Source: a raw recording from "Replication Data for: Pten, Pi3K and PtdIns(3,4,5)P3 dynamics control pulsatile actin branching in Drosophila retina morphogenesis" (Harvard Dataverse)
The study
The authors film living Drosophila retinas (pupal, inferred; exact age not recorded) by confocal microscopy, mostly one projected stack a minute for about an hour. They compare wild-type eyes with pten3, Pi3K21B and Rac1 Rac2 mutants, Rac1 overexpression and Pi3K-CAAX clones, using reporters of junctions, F-actin, myosin II, Abi, PIP3, Rac1, Pi3K and Pten.

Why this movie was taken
It is one of three wild-type Rac1 recordings listed alongside three from pten3 mutant eyes, apparently for comparison. Grey shows GFP-tagged Rac1, so brightness reports where the tagged protein is, not whether it is active. The view is face-on: in each ommatidium, four cone cells lie inside two primary pigment cells, surrounded by lattice cells and bristles. Single panel, no labels; 68 frames about 60 s apart, 0 to 67.0 min; 0.106 µm per pixel stated, but the movie is downscaled. No stimulus is recorded. The authors aligned in z, smoothed and projected the stacks; this file is the pixelwise maximum of two projections, apparently from different depths, so depth cannot be read. Dark edges, changing visible area and overall fading can reflect focus drift or bleaching; sudden whole-field jumps are probably stage, focus or animal movement.

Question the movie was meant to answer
Where is Rac1-GFP in the wild-type retinal epithelium, and does its level or distribution change over about an hour?

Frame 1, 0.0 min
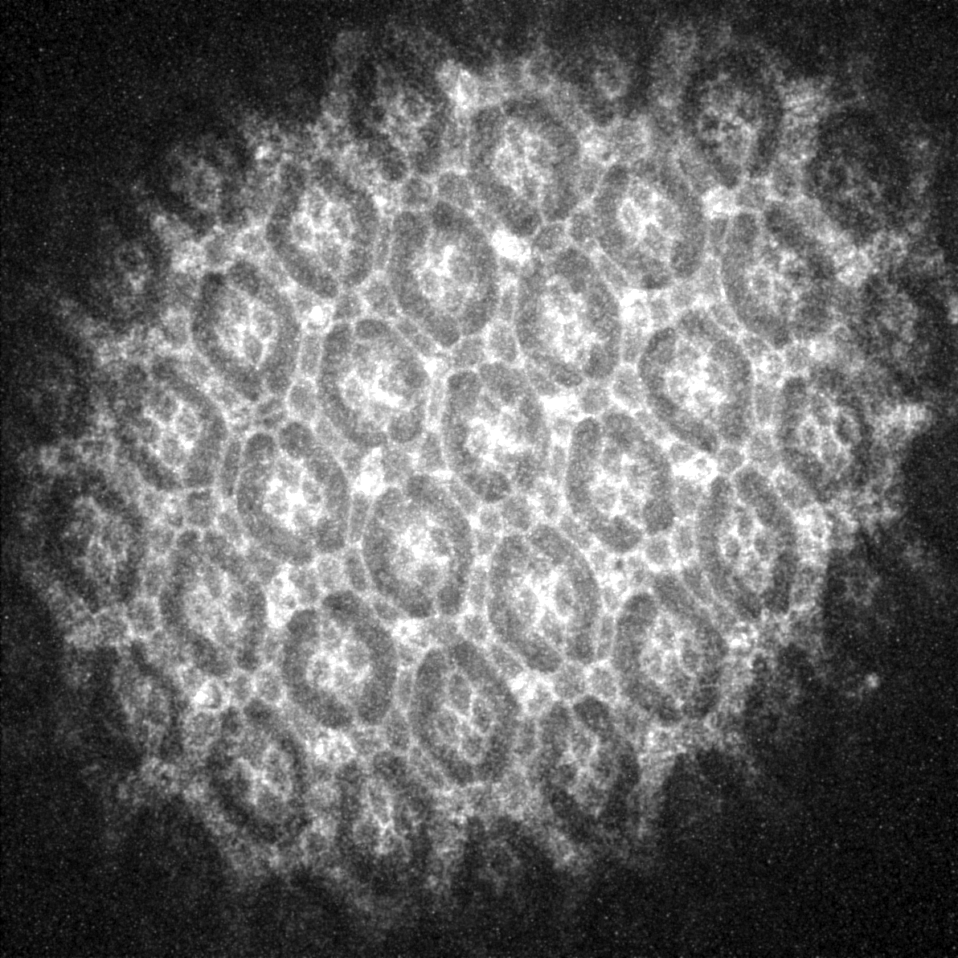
The wild-type pupal retina is a sheet of repeating ommatidia whose cells settle into shape by adjusting their shared contacts. In each unit, four cone cells sit inside two curved primary pigment cells, and narrow lattice cells and bristle groups fill the space between neighbouring units. Rac1 is a small GTPase that switches between a GDP-bound and a GTP-bound form. In other work, active Rac1 at membranes recruits the SCAR/WAVE complex, which includes Abi, and so drives Arp2/3-branched actin. That protrusive network can expand contacts against myosin II contraction. The movie asks where the Rac1 pool sits and whether it shifts over an hour; GFP cannot show which molecules are active.

At the start the lattice is already well ordered, with slender lattice cells mostly in single file between ommatidia. Rac1-GFP is present in every cell type but unevenly. It outlines lattice cells above a diffuse interior signal, is strong among the cone cells and in compact patches, probably bristle groups, and is weakest across the primary pigment cells. The cone-cell enrichment may partly reflect closely packed membranes, or deeper signal merged by the projection. The dim outer ommatidia probably curve out of focus, so they do not indicate less Rac1.

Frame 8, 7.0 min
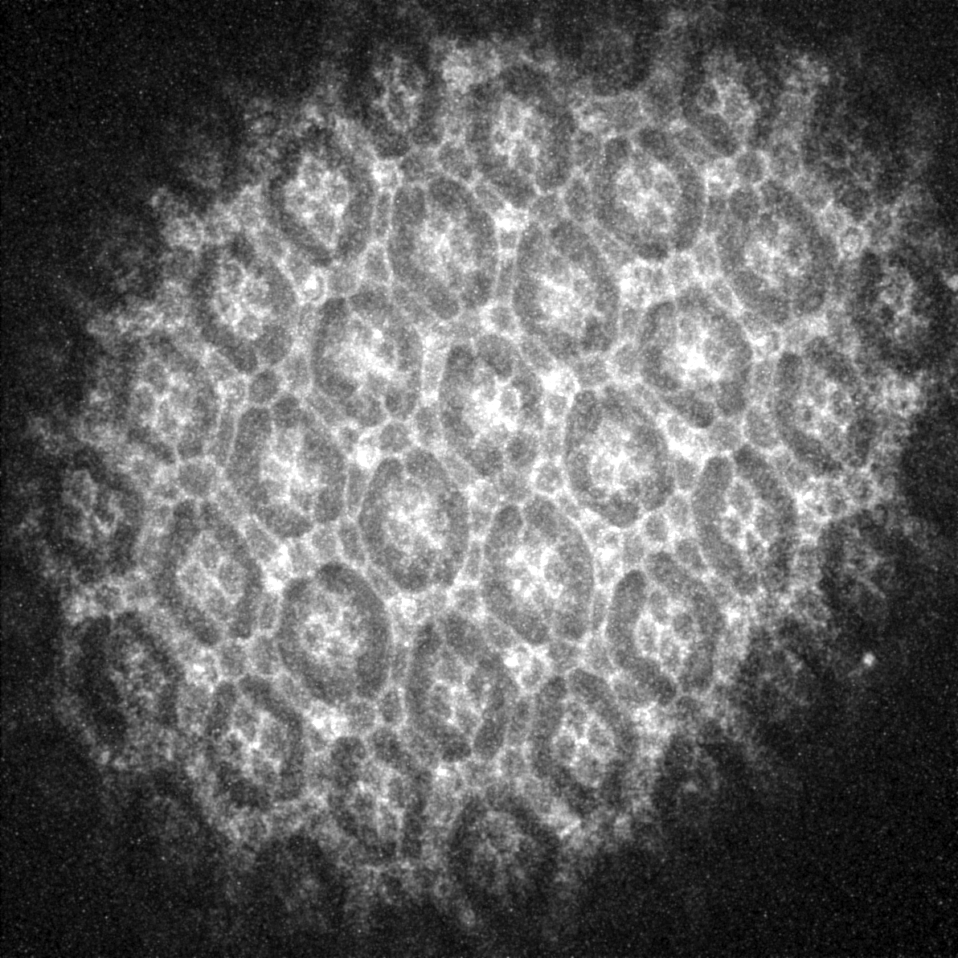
The epithelium holds its architecture over these seven minutes, and its Rac1 pool keeps the same uneven pattern. Rac1-GFP remains strongest among the cone cells and in the presumed bristle groups, outlines the lattice cells, and stays low across the primary pigment cells. The ommatidia slide together in one direction, by about a fifth of their length, with their neighbours unchanged. Most of that comes in two small steps, at 2 and 5 min, so it is movement of the whole eye or the stage, not cells rearranging.

Within ommatidia, the cone cells alternate between crisp outlines and a diffuse glow from minute to minute, without a lasting trend. Sampling of slightly different depths probably explains this better than Rac1 leaving and rejoining membranes, though the merged projection cannot exclude some real exchange. The presumed bristle patches also flicker, so their lower brightness in places is not good evidence of Rac1 loss.

In other work, lattice-cell contacts lengthen and shorten over minutes. Such pulsing could continue here while total Rac1 stays steady, because local activation need not move much protein.

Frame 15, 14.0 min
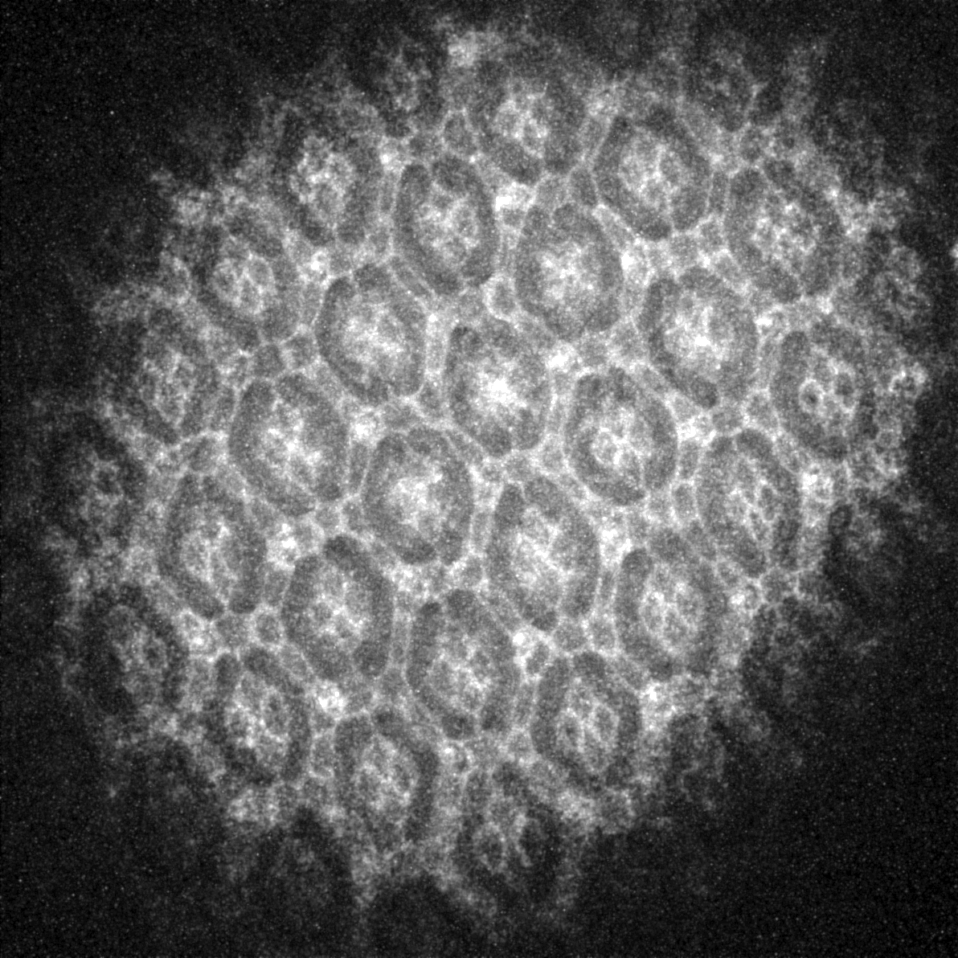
One small cell at a corner of the central lattice begins to lose its apical surface, while the rest of the retina keeps its arrangement. Its outline was steady before, then shrinks by about a third between 8 and 14 min, and its Rac1-GFP rim brightens. Neighbouring cells stay in place and show no such shrinkage, so apical constriction fits better than a focus change. In other work, surplus cells between ommatidia are removed by apoptosis (PMC1950886); this may be the start of such a removal, but nothing here reports death. The cell sits where the alternating pattern predicts a bristle group, so it could also belong to an incomplete one.

Elsewhere Rac1-GFP still outlines lattice cells, concentrates in cone cells and presumed bristle groups, and stays low in primary pigment cells. The eye drifts as a unit.

The cone cells now help explain their changing appearance. Quartets toward the edge of the visible eye show sharp Rac1-rich contacts around darker interiors, whereas central quartets have a diffuse glow. Because the eye is domed, the same optical range probably crosses central and outer ommatidia at different cell heights.

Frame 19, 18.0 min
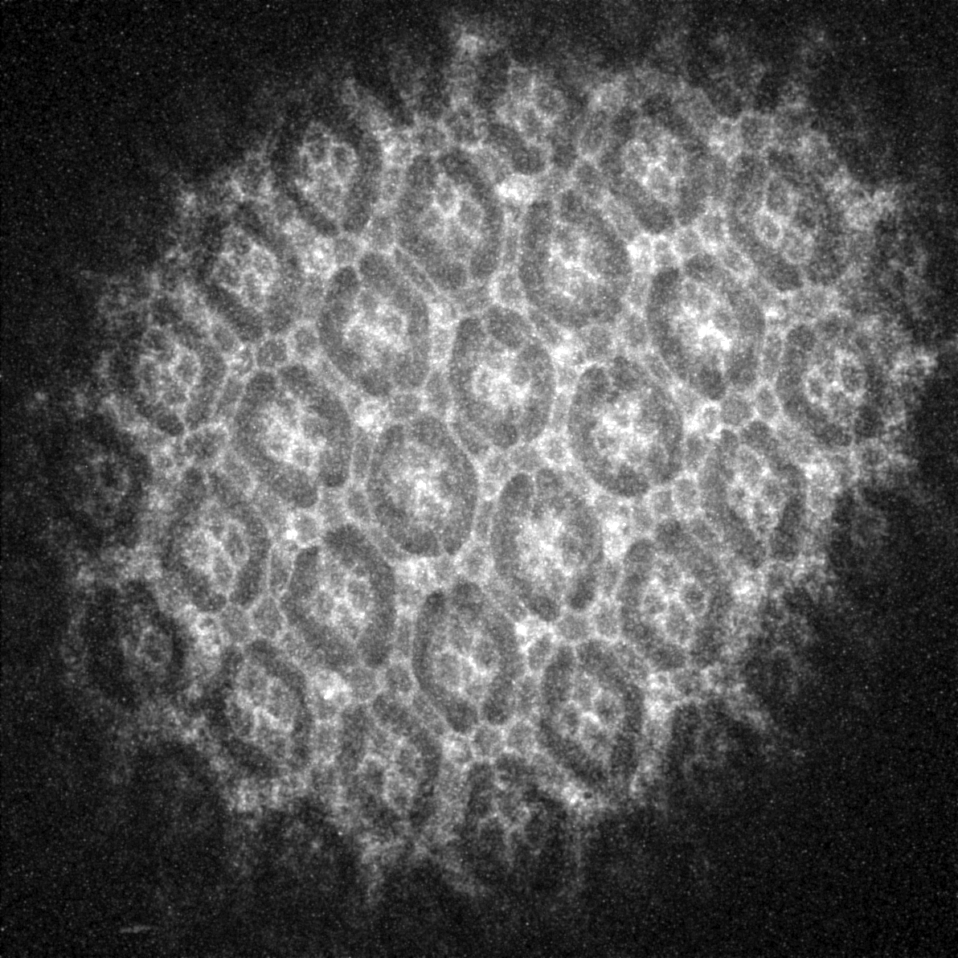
The constricting cell in the central lattice keeps closing: by 18 min its apical outline is about 60% smaller than at the start, and its Rac1-GFP rim stands out brighter than ordinary lattice contacts. Crowded membrane as the cell narrows could raise this signal without new Rac1 arriving; protrusions from its neighbours could too. Other central lattice cells I can follow retain their neighbours as the eye drifts slightly further.

Most cone quartets become slightly crisper together over these minutes, in the centre as well as near the margins, while the visible part of the eye shrinks a little. A shared change could be a Rac1 response, but the loss of outer ommatidia at the same time fits a small focus shift through the domed eye better. I see no trend I would call recruitment.

Rac1 at cell outlines and in cell interiors is expected from its biochemistry: in other work, a lipid tail anchors Rac1 to membranes, while RhoGDI keeps inactive Rac1 soluble. Cells here probably hold both pools, though the merged projection cannot separate cytosol from membrane seen face-on.

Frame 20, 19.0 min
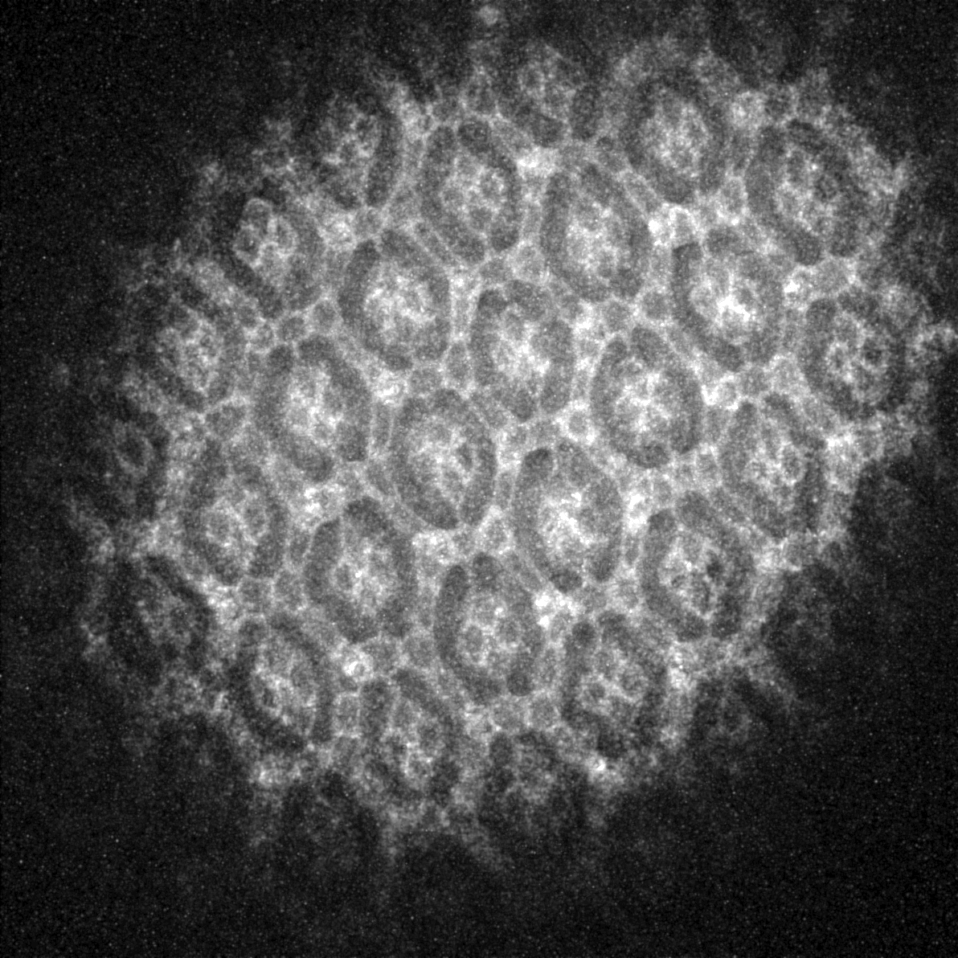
The whole retina moves abruptly in this minute, and this does not rearrange its cells. Central and outer ommatidia shift the same way by about a quarter of an ommatidium's length, much faster than the earlier drift, and they keep their positions relative to one another. Cells remodelling their contacts would move by different amounts and distort the lattice, so a twitch of the pupa or a stage slip is likelier than morphogenesis.

The constricting lattice cell is now almost closed, with hardly any interior left inside its Rac1-rich rim. It had been shrinking for about ten minutes before the jump, so the jump did not cause this.

Rac1-GFP keeps its wider pattern: high in cone cells and presumed bristle groups, along lattice-cell outlines, and low in primary pigment cells. Individual cone quartets change sharpness as the eye moves, as expected if the domed eye is sampled at new heights. I see no tissue-wide Rac1 redistribution, and small brightness comparisons across this jump are unreliable.

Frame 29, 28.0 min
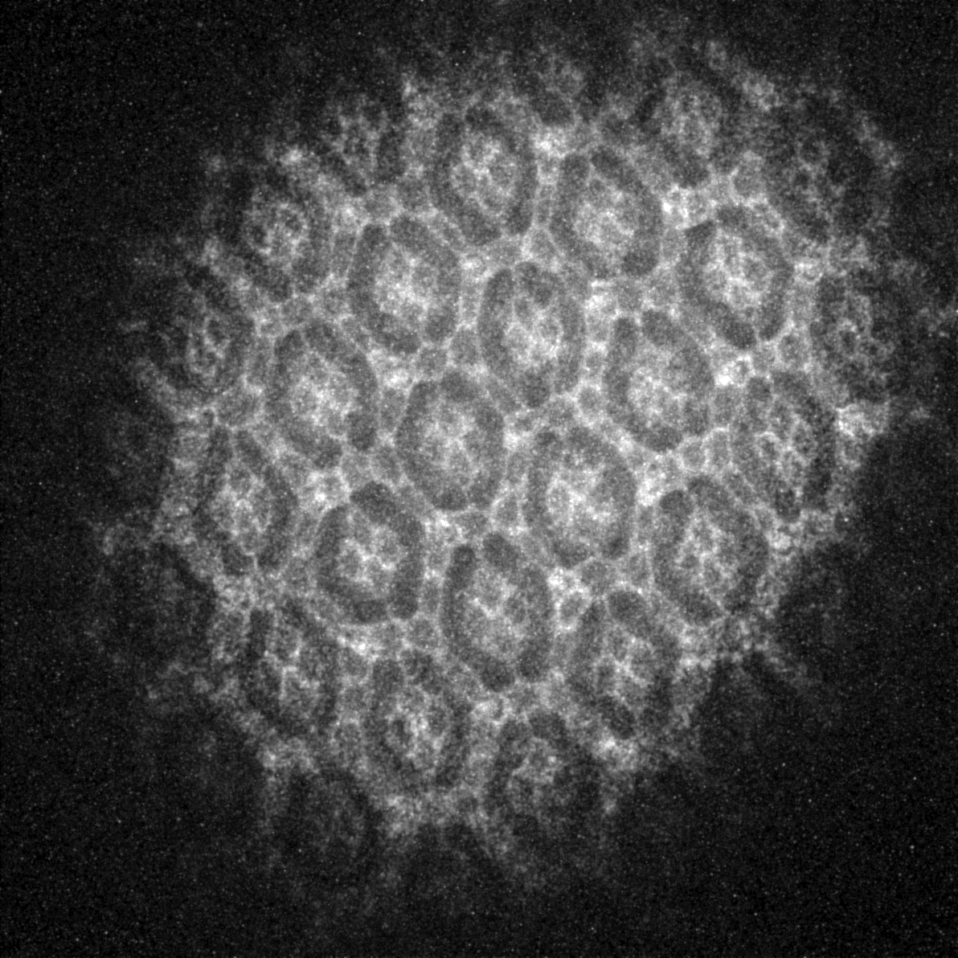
A lattice cell has lost its apical surface. By about 20 min its outline closes, and a compact Rac1-GFP patch fills the corner where it was. The patch rises to about 1.8 times its surroundings by 25 min, as bright as the presumed bristle groups, then narrows. In other epithelia, neighbours of a dying cell crawl beneath it with Rac1-dependent protrusions and help seal the gap (PMC7810754). The patch may be such protrusions, or crowded membrane of the closing cell; the reporter cannot say whose Rac1 it is or whether it is active. The cell has probably been removed, though it could have slipped below the sampled depth.

The rest of the lattice I can follow keeps its neighbours while ommatidia drift together by a small fraction of their length. Rac1-GFP keeps its cell-type pattern.

Outer ommatidia dim on roughly opposite sides of the eye, and most cone quartets sharpen, so a slight focus shift relative to the dome fits. Central ommatidia also fade by about a tenth, with pigment, lattice and cone cells falling in proportion, which suggests bleaching or focus rather than Rac1 loss from one cell type.

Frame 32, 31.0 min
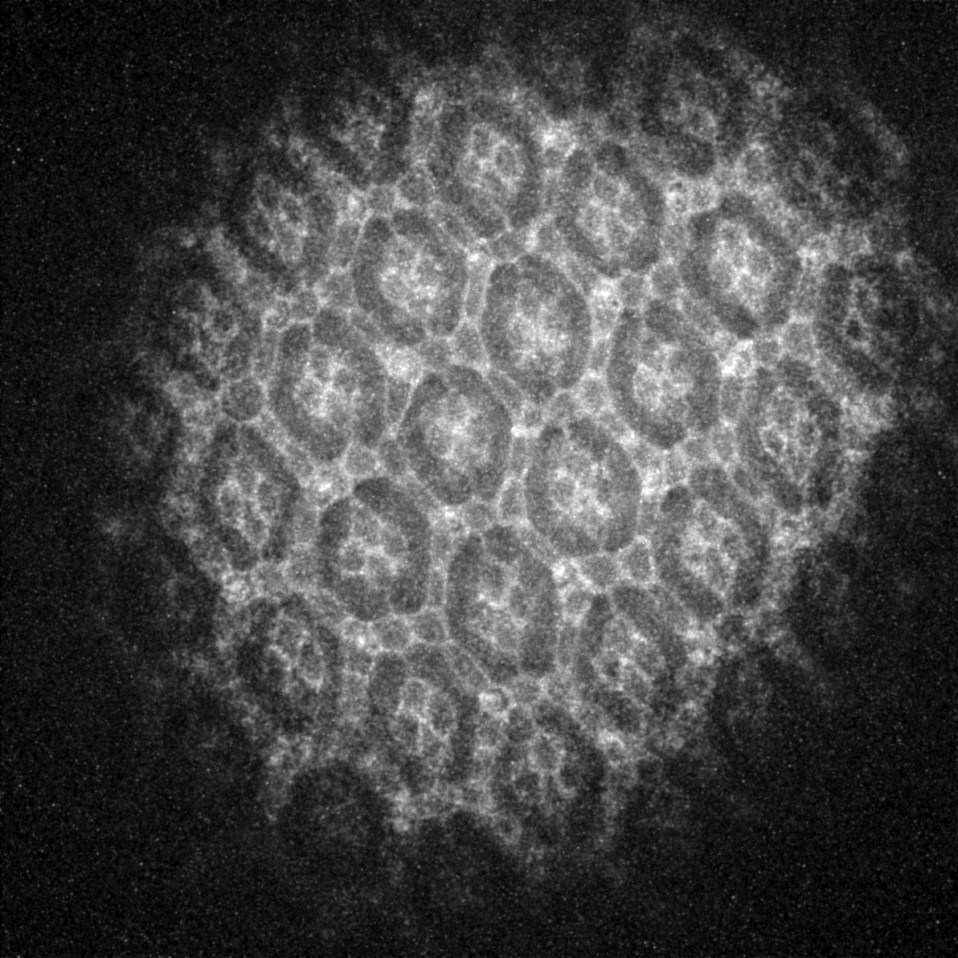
The retina holds its lattice over these three minutes, and the corner where a cell was lost stays closed. Its Rac1-GFP patch remains about 1.8 times as bright as its surroundings, so this is a local accumulation lasting many minutes rather than a flicker. The ommatidia shift together by a small fraction of their length, mostly after 29 min, and the other lattice cells I can follow keep their neighbours.

The presumed bristle groups show some internal structure. Individual frames show small Rac1-rich rings with dark gaps inside, and combining neighbouring minutes shows at least one group as an outer ring around a bright core. In other work, the socket cell surrounds the shaft where it emerges (PMC7004564), so the ring and core may be socket and shaft cut at a favourable height. That supports the bristle identity, and suggests that closely packed membranes contribute to their high signal. It does not show Rac1 being recruited there.

Cone quartets still vary in sharpness between frames. Shifting focal depth explains this better than a coordinated Rac1 response.

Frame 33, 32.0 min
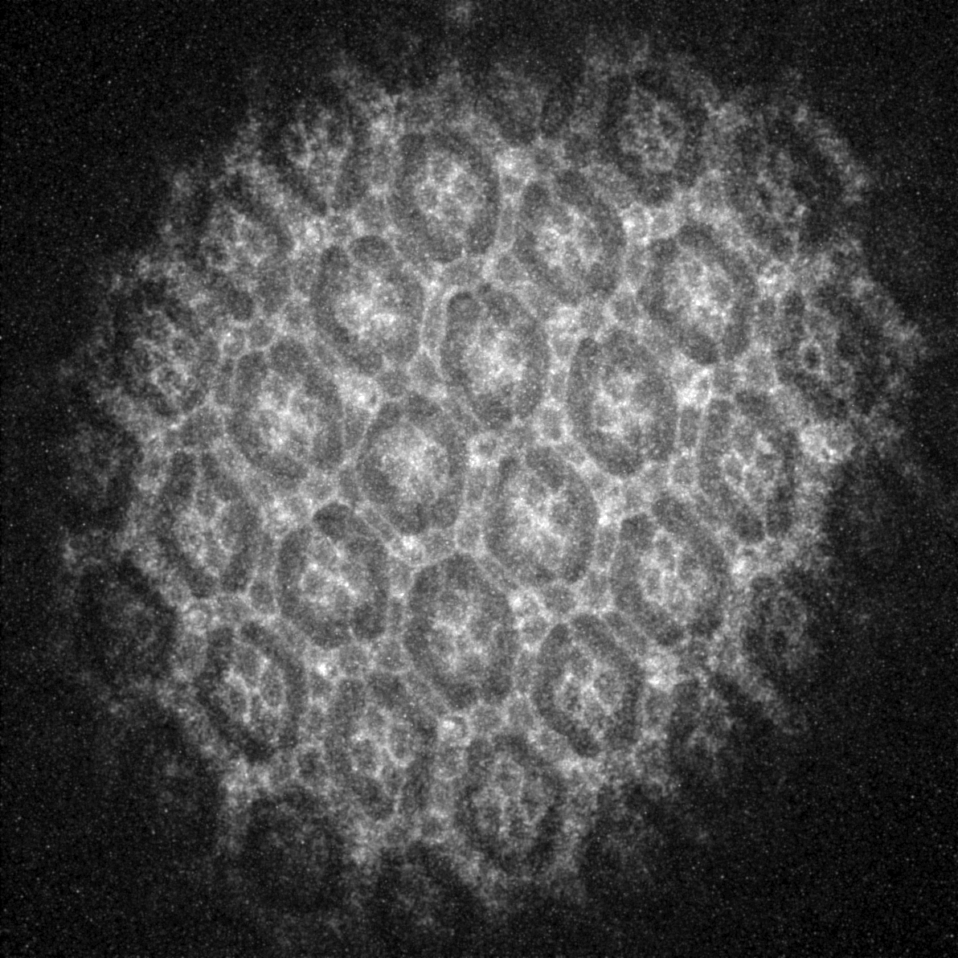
The retina makes a second abrupt move, opposite to the one at 19 min, without rearranging. Central and outer ommatidia shift together by more than a third of an ommatidium's length, which carries the eye most of the way back to where it lay before the first jump. A reversible shift of the whole sheet fits a pupal twitch or stage slip, not remodelling.

The Rac1-rich patch at the closed lattice corner survives this move. It also kept its brightness as the sampled depth changed, so a momentary focus effect is a poor explanation for it.

Rac1-GFP now shows in outer ommatidia around much of the eye, including units on opposite sides that were almost dark a minute ago. Synthesis or recruitment is unlikely to do this in a minute, whereas a better focus on a domed eye would. This recovery makes bleaching a poor explanation for much of the earlier outer dimming, though not for the slower fading in the centre.

Rac1 still favours cone cells, lattice cells and presumed bristle groups over primary pigment cells, so the wider pool appears unchanged by the movement.

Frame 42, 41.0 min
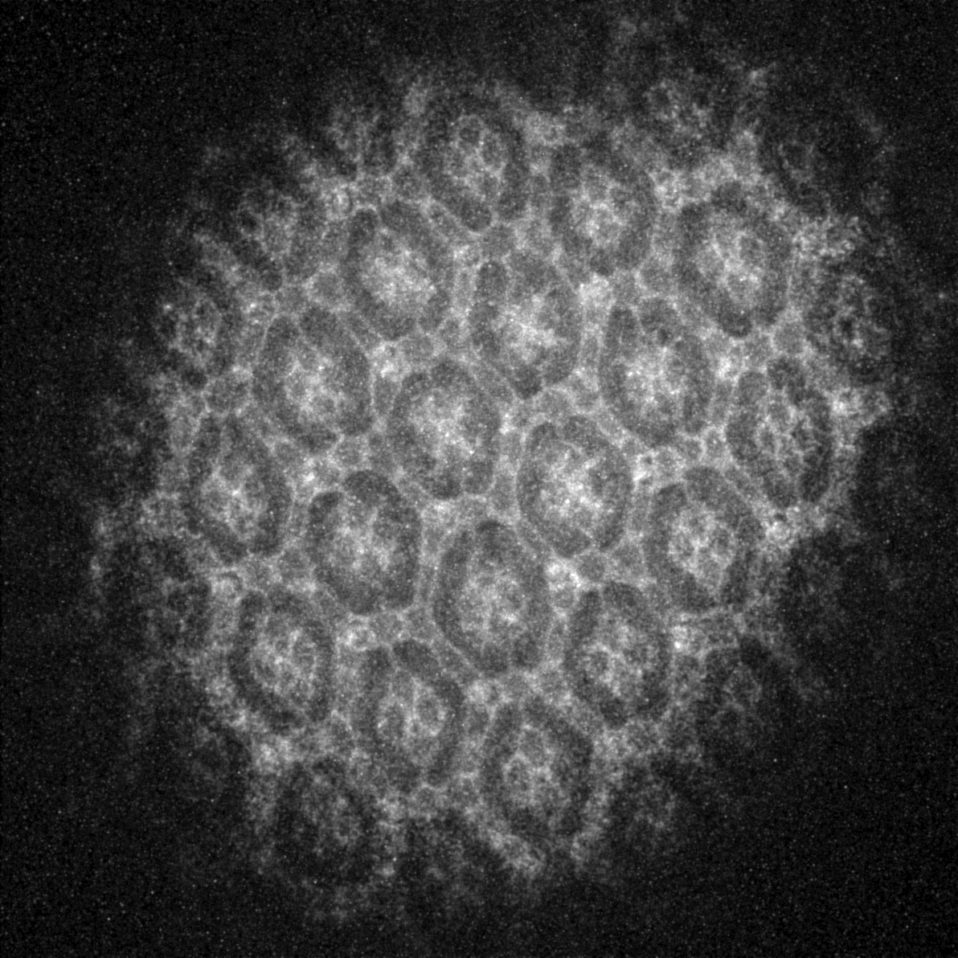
The retina slides back after the second jump and keeps its Rac1 pattern. Ommatidia move together by nearly a third of their length, fastest in the first two minutes, and by 41 min they are close to where they lay before that jump. The spacing between units stays about the same, and the lattice cells I can follow keep their neighbours. This return looks like mechanical recoil, with the earlier drift continuing, rather than cells pulling on one another.

At the corner where a lattice cell was lost, the Rac1-GFP patch narrows to a small spot and starts to weaken by 40 min. The cell has not reopened, and its former neighbours now approach one another across the spot. This fits a seal being completed, though the projection cannot show what happens beneath.

The outer ommatidia change unequally: several ahead of the slide dim, while one on the trailing side becomes clearer. A domed eye sliding or tilting through the sampled heights explains this better than a symmetric focus change. Rac1 remains low in primary pigment cells and higher in cone cells, lattice cells and presumed bristle groups, so two jumps have produced no lasting tissue-wide redistribution I can detect.

